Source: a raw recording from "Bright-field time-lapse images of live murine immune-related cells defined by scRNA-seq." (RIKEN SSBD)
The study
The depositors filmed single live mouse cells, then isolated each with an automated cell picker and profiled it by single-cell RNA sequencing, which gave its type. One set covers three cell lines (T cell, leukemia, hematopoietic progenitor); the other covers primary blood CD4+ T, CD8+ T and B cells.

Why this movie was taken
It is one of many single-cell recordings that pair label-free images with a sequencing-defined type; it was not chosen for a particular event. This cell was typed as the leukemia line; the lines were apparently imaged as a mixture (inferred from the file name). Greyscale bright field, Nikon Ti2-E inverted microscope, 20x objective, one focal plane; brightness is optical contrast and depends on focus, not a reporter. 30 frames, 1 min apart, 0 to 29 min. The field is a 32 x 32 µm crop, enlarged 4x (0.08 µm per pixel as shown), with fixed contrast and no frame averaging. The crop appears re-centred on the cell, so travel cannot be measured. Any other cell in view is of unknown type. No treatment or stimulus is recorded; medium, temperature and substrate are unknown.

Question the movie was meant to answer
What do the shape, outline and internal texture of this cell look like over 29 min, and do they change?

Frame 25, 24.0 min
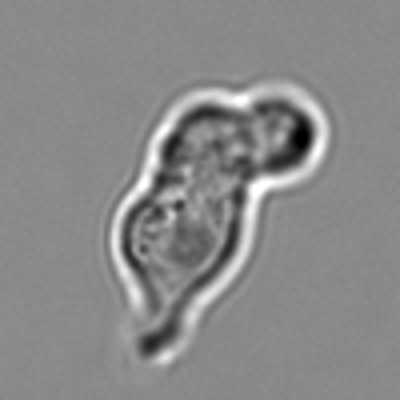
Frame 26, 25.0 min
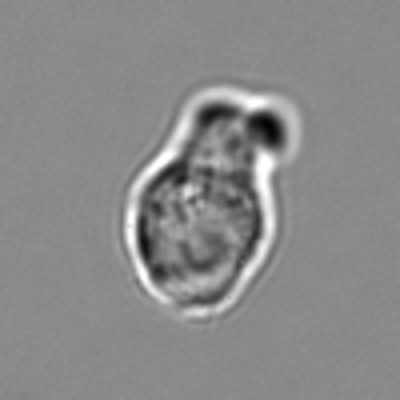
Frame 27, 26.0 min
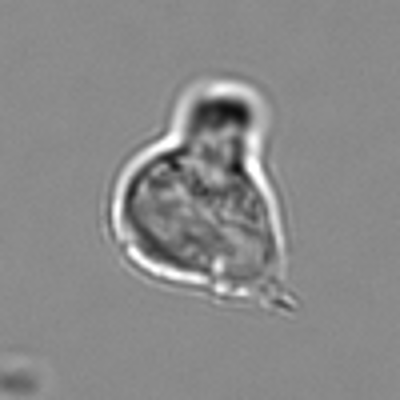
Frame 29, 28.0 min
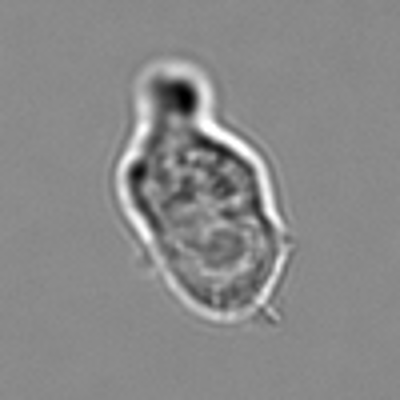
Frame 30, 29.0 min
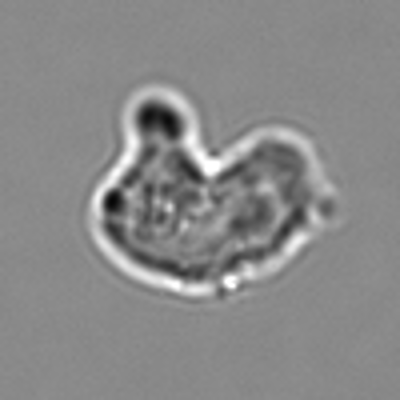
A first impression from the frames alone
A passing object gives a hint of real travel, with the front leading. The notes treat travel as hidden by re-centring. A dark, defocused object enters the crop at 26 min, lies roughly 3.5 µm nearer the knob-side end of the field at 27 min, and is gone at 28 min. If it was stationary, the cell moved about that far in one minute with its ruffling end leading and its knob trailing. Its exit at 28 min also fits the new front, which lies on the side away from the object. This would be the only direct evidence in the movie that the knob is a rear. The weakness is that there is one object, one interval, and it may be floating. The positions are seen in the frames (estimated by eye); the travel is inferred.

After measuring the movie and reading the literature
Crawling leukemia cell usually keeps its knob behind
A speck that seems to drift through the view stays fixed against a faint background pattern, so it was this one mouse leukemia cell that moved, about 4 µm in that minute and about 93 µm relative to the camera in 29 minutes, and in 19 of 23 scored steps it moved away from its knob.

Does a blurred speck crossing the corner of a re-centred crop show that this mouse leukemia cell travels, and with which end in front? Yes for travel relative to the camera, and usually with the knob behind. Two things could not be tested: drift of the dish outside one interval, and the mechanism.

The speck is real. It appears in 2 of 30 frames, 27 and 28, and shifts about 3.6 µm toward the knob end; the reader's estimate of 3.5 µm was good. What mattered was whether the speck floated past or the view slid over it.

The blank-looking background answers this. It carries a faint pattern that shifts by the same 3.6 µm, even with the speck's corner masked. A stationary speck should also enter and leave exactly when it does. The pattern is fixed to the camera: all 6 frames that overlap a movie from another plate match it at the predicted place.

Could cropping, enlargement or averaging have made this? Re-centring does create the speck's apparent motion; that is the finding. Enlargement cannot make a pattern shift with the crop, and no frames were averaged. Fixed-pattern registration therefore measures the crop's own moves.

Following the pattern gives the hidden path: net 93 µm in 29 min, median step 4.3 µm per minute. Separate six-frame blocks agree at 4 of 4 splits, including one odd 17.6 µm step. Four of five other movies moved 3.2 µm or less. This is 1 of 4 leukemia cells viewed, so it says nothing about the type.

With the knob marked by hand, not blind, the cell moved away from it in 19 of 23 steps (mean cosine 0.64). Shuffled directions already give 0.51, because the knob is mostly up and the motion mostly down; the excess is modest (p=0.003-0.005), and 9% of circular shifts do as well. Using the knob at the end of each step gives 20 of 23 (mean 0.71, p=0.0002), as a trailing part would. A crude automatic finder gave a weaker 0.49, p=0.03. Four steps ran the other way, including 28-29, when the cell turned. So the speck is not the only evidence for a rear, as the reader supposed, and the rule is not absolute.

Crawling is inferred. A round progenitor in plate5_63 moved about 80 µm and then stopped, so flow or dish movement can occur here. The still speck argues against both for one minute, unless it is dirt in the optics.

Leukemia cells crawling with uropods are known; the nearest paper opened is PMC9763939. What is left as new is the recovery of a path from these crops.

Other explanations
1. Floating debris passing a still cell (<3%). Against: the background moved with the object, and the object did not move or change blur. A free 2-3 µm particle should diffuse micrometres per minute (estimate from established physics).
2. Stage or dish drift as the main cause (about 7%). The pattern is camera-fixed so it cannot exclude this. The object excludes it for 27->28 only if it lies on the dish. Against over the whole movie: heading changes, link to shape, and 4 of 5 movies on other plates almost still. The 17.6 µm step is a real shift in the camera frame but could contain a dish jump.
3. Passive transport by flow (about 10%). For: a round, knobless progenitor in plate5_63 moved about 80 µm by frame 12 and then stopped. Against: heading follows shape here.
4. The object is dirt in the light path (about 10%, not excluded; the overlap with another movie does not cover its place). The cell's motion relative to the camera stands; the drift check would be lost.
5. Re-centring jitter from shape change (<3%): centroid offsets are small, and corrected; net travel is 93 µm.

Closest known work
- PMC9763939 (nearest; opened passages): human B-cell leukemia lines; MEC-1 cells are polarised with pronounced uropods and migrate actively when confined under agarose. Same: crawling leukemia cell with a uropod. Differs: human, confined, tracked in whole fields.
- PMC7010256 (opened passages): human CLL cells with leading edge and uropod; polarised cells are more motile than round ones. Same: shape tied to motility. Differs: human, whole fields.
- PMC11355451 (opened passages): alignment from background features to correct stage drift. Same: registration by background. Differs: whole fields, removes drift; here a residual camera pattern recovers the path of a re-centred crop.
- PMC3428288 (abstract only): T-cell front and rear uropod.
Left as new: only the recovery of this cell's path from these crops.

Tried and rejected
- Mask centroids of the object (3.0 µm): biased by the cut edge.
- First registration of frames 6->7 picked a wrong peak, (34,-15). Multi-frame links give (-47,27), confirmed by block mosaics (-122,47 predicted and found, z 22.4 v 10.5).
- 19 of 84 pairwise links fell below the confidence cut and were not used.
- Automatic knob finding picked ruffles or front in several frames. Hand marks were not blind.
- Sub-pixel background fit on enlarged images failed (correlation 0.04, no high-pass), so background shifts are whole native pixels (0.32 µm).
- The last frame of plate5_63 could not be linked; its printed net and path length are invalid.
- Frames 7-9 did not match the plate6_81 mosaic; little or no overlap is predicted there.

